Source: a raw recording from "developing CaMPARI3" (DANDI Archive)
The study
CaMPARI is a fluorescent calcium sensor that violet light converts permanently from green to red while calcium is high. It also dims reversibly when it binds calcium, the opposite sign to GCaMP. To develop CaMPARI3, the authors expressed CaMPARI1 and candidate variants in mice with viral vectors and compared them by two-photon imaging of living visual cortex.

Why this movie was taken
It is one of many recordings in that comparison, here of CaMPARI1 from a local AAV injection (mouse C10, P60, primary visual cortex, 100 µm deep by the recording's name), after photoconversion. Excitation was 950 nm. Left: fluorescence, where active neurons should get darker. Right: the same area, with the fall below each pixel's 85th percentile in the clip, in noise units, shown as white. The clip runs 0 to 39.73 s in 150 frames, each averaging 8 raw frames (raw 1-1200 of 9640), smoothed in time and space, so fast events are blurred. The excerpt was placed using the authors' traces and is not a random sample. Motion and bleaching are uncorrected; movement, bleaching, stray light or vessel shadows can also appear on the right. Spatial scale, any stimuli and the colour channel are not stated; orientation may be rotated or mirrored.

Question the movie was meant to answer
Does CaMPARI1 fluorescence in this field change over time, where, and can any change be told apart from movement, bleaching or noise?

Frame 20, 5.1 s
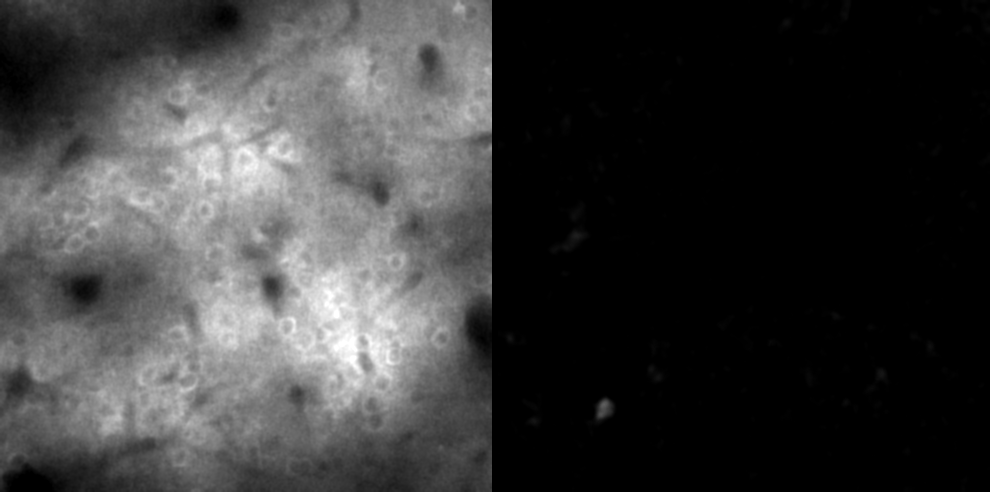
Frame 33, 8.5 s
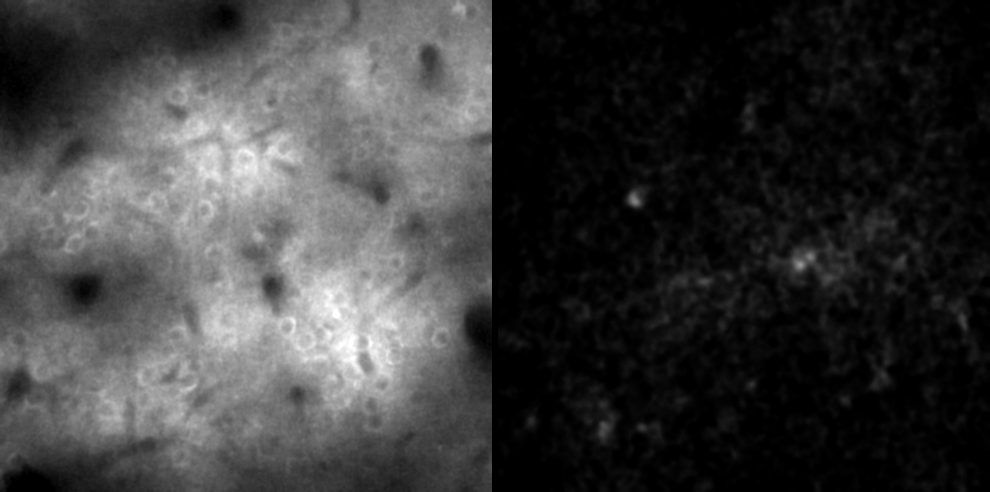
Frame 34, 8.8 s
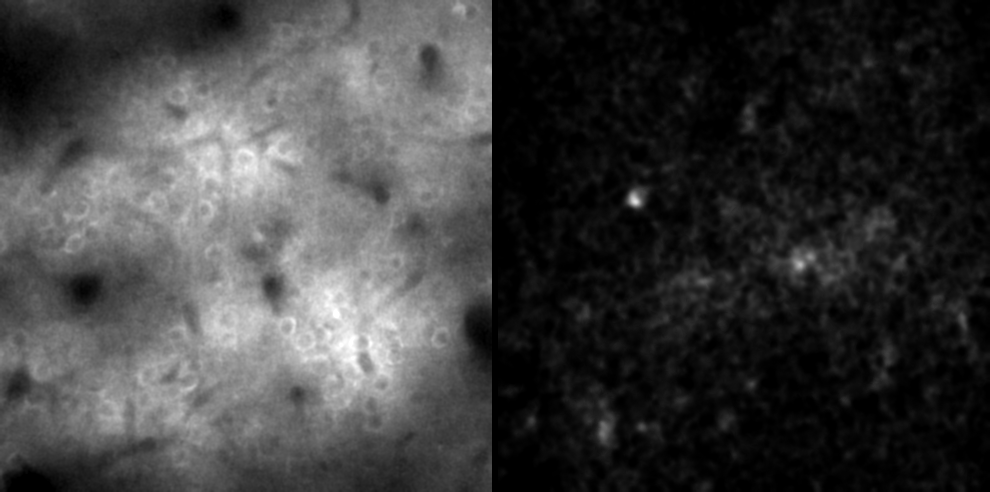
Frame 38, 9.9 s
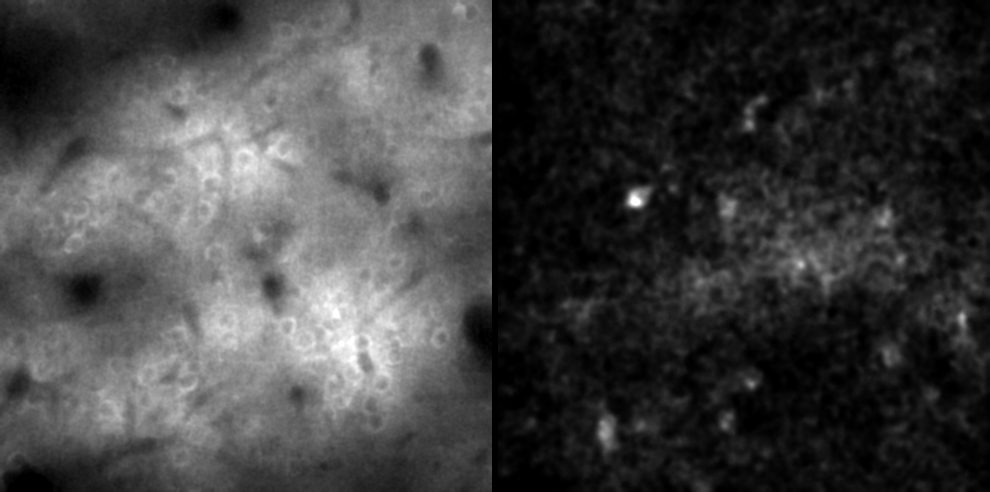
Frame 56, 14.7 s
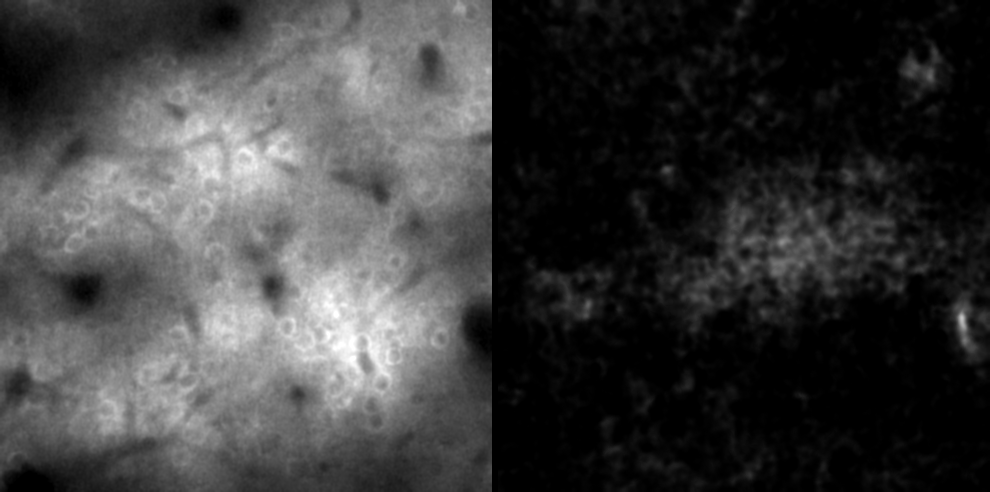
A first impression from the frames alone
Off-schedule onsets fall near the midpoints of the 12 s cycle, suggesting a hidden 6 s rhythm. The shared dips begin near 8.3, 20.3 and 32.3 s. The first neuron starts just before 2 s and the pair starts weakly at about 14 s, so both lie about 6 s from a shared dip. Apart from the 29.3 s site and a few brief or weak ones, the clearer compact events start near a 6 s grid (2, 8, 14, 20, 32 s). One explanation is a stimulus that alternates or steps every 6 s, with half the presentations driving the field weakly. In that case the pair's 14 s event is not spontaneous, which weakens the argument that the two cells share an unscheduled input. No clear event is noted near 26.3 s, and the grid was drawn after seeing the data, so confidence is low to moderate.

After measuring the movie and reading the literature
No sign of a hidden 6-second rhythm
In five of six excerpts the brain tissue dims at the same point of a 12-second cycle, which matches the picture timing of an earlier study of this kind, and events in between show no excess at the half-way point, although very weak ones could be missed.

The two tests the reader asked for, folding the full recording and reading the stimulus log, could not be run. Everything below rests on excerpts of about 40 s or less.

CaMPARI1 dims when calcium rises, so a local dark dip suggests an active cell. The first reader saw shared dips near 8, 20 and 32 s, noticed onsets near 2 and 14 s, and proposed a hidden 6 s stimulus.

The dips are real: 7-21% below the local surround, with image shift no more than 0.05 px. The first cell starts at 1.5-2.0 s. The pair's early dip starts between 12.1 and 14.3 s depending on the criterion, so "14 s" is soft. Other events miss the grid: a cell at 17.2-18.0 s, one near 29 s, and field falls at 18.0 and 29.7 s. The last is steeper than two of the three scheduled falls, so the cycle is not clean in this clip.

The other movies start at different points of equally long recordings, so a schedule can be checked in absolute time. In five of six movies, 15 of 15 cycles show a field drop 8.4-9.6 s into a 12 s cycle, as late as 273 s; mid-cycle windows show one in 2 of 17. rec_15977350 has no clear schedule, and rec_15977370 also has a steeper drop before one scheduled one. Smoothing or excerpt choice cannot set a common phase.

Events between presentations show no mid-cycle excess once cells firing together are counted once: 8 volleys seen, 9.3 expected at phase 2.0. Counted singly, rec_15977326 leans that way (7 vs 3.3), but that becomes 2 vs 1.6 merged. The 59 sites that respond on schedule dim by over 3% at mid-cycle in 2 of 199 chances. The limits are sensitivity and noise: injected 12% dips were recovered in 34 of 37 cases, 5% dips in 2 of 39, and the sign-inverted detector finds many events too. A very weak mid-cycle drive stays open.

The cause is inferred. The record states no stimulus. An earlier CaMPARI2 study in mouse V1 used 950 nm, 30 Hz and 4 s gratings followed by 8 s blank; a later study with CaMPARI1 used 4 s gratings and 4 or 8 s gray. Starting in the blank gives gratings at 8-12, 20-24 and 32-36 s, which fits. Events in between are probably spontaneous, with possible offset responses, neither tested here.

The events are partly confirmed, the 6 s rhythm is not supported, and nothing new remains beyond recognising a schedule that fits published practice.

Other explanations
1. Stimulus every 6 s with half the presentations weak (the reader's reading). For: events near 2 and perhaps 14 s; unmerged lean in rec_15977326. Against: no volley excess, 2 of 17 mid-cycle field falls, scheduled sites silent at phase 2 (2 of 199), off-grid events. Very weak drive not tested. About 5%.
2. Offset responses after the grating. For: pair's weak dip from 12.1-14.3 s; rec_15977326 onsets at phases 0.2-2.1 s. Against: the pair does not repeat it at 24 or 36 s; offset time is inferred. About 30% for the pair's dip.
3. Spontaneous or up-state activity under light anaesthesia. For: scattered phases; field falls at 18.0 and 29.7 s. Anaesthesia is not stated in the record. About 60% as main source of unscheduled events.
4. Movement, neuropil or detector noise. Shift at most 0.05 px, and the named dips exceed the annulus. But the sign-inverted detector finds 18-30 events per movie against 16-48 real, and more than real in rec_15977344 (28 vs 25) and rec_15977350 (19 vs 16); inverted counts include recoveries and were not filtered. Single weak detections are not trusted. The vessel-edge fall (329,464) is probably drift.
5. Chance and post-hoc selection: two of three off-schedule events near mid-cycle, p about 0.065 before correction.

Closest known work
Nearest: PMC6202339 (opened, passages): CaMPARI2, lightly anaesthetised mouse V1, same wavelength and rate, 4 s grating + 8 s blank = 12 s. Same: period, imaging after photoconversion. Differs: CaMPARI2; no mid-cycle rhythm in the passages read.
PMC9871923 (opened, passages): CaMPARI1 and CaMPARI2 in V1, negative responses, 4 s grating + 4 or 8 s gray. Same: CaMPARI1, a 12 s option. Differs: no 6 s event in the passages read.
PMC10849505 (abstract only): V1 activity at omitted expected stimuli after training. Differs: trained sequences.
Left as new: nothing established; only the identification of the schedule in this archive.

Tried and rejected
Not possible: folding all 9640 raw frames and reading the stimulus log, the two tests the reader asked for.
Period scan, 3-14 s: no movie's unscheduled onsets favour 6.0 s. rec_15977370 has 6 s resultant 0.48, p = 0.026 uncorrected for five movies, best period 6.2 s, but its onsets cluster at phases about 0-1.6 and 4-7, not 2 and 8.
Pooled onset test at phase 8.6 (74 seen, 26 expected): direction kept, its p of about 1e-18 dropped, since cells in one volley are not independent. Enriched in 4 of 5 movies, not rec_15977364.
rec_15977350: 3 of 3 cycles have a drop in the scheduled window, but it has 7 drops in 30 s, two of the three steepest elsewhere, and 8 s fits better (37% vs 23%). Treated as no clear schedule.
Averaging and excerpting: 8-frame averaging and 0.4 s smoothing blur onsets by a fraction of a second but cannot make a 12 s cycle aligned across excerpts. Excerpts were placed on clear dips, which could inflate dips but not set a common phase. The 85th-percentile display exaggerates slow loss (field falls about 10% here), so I used detrended raw fluorescence for the field.

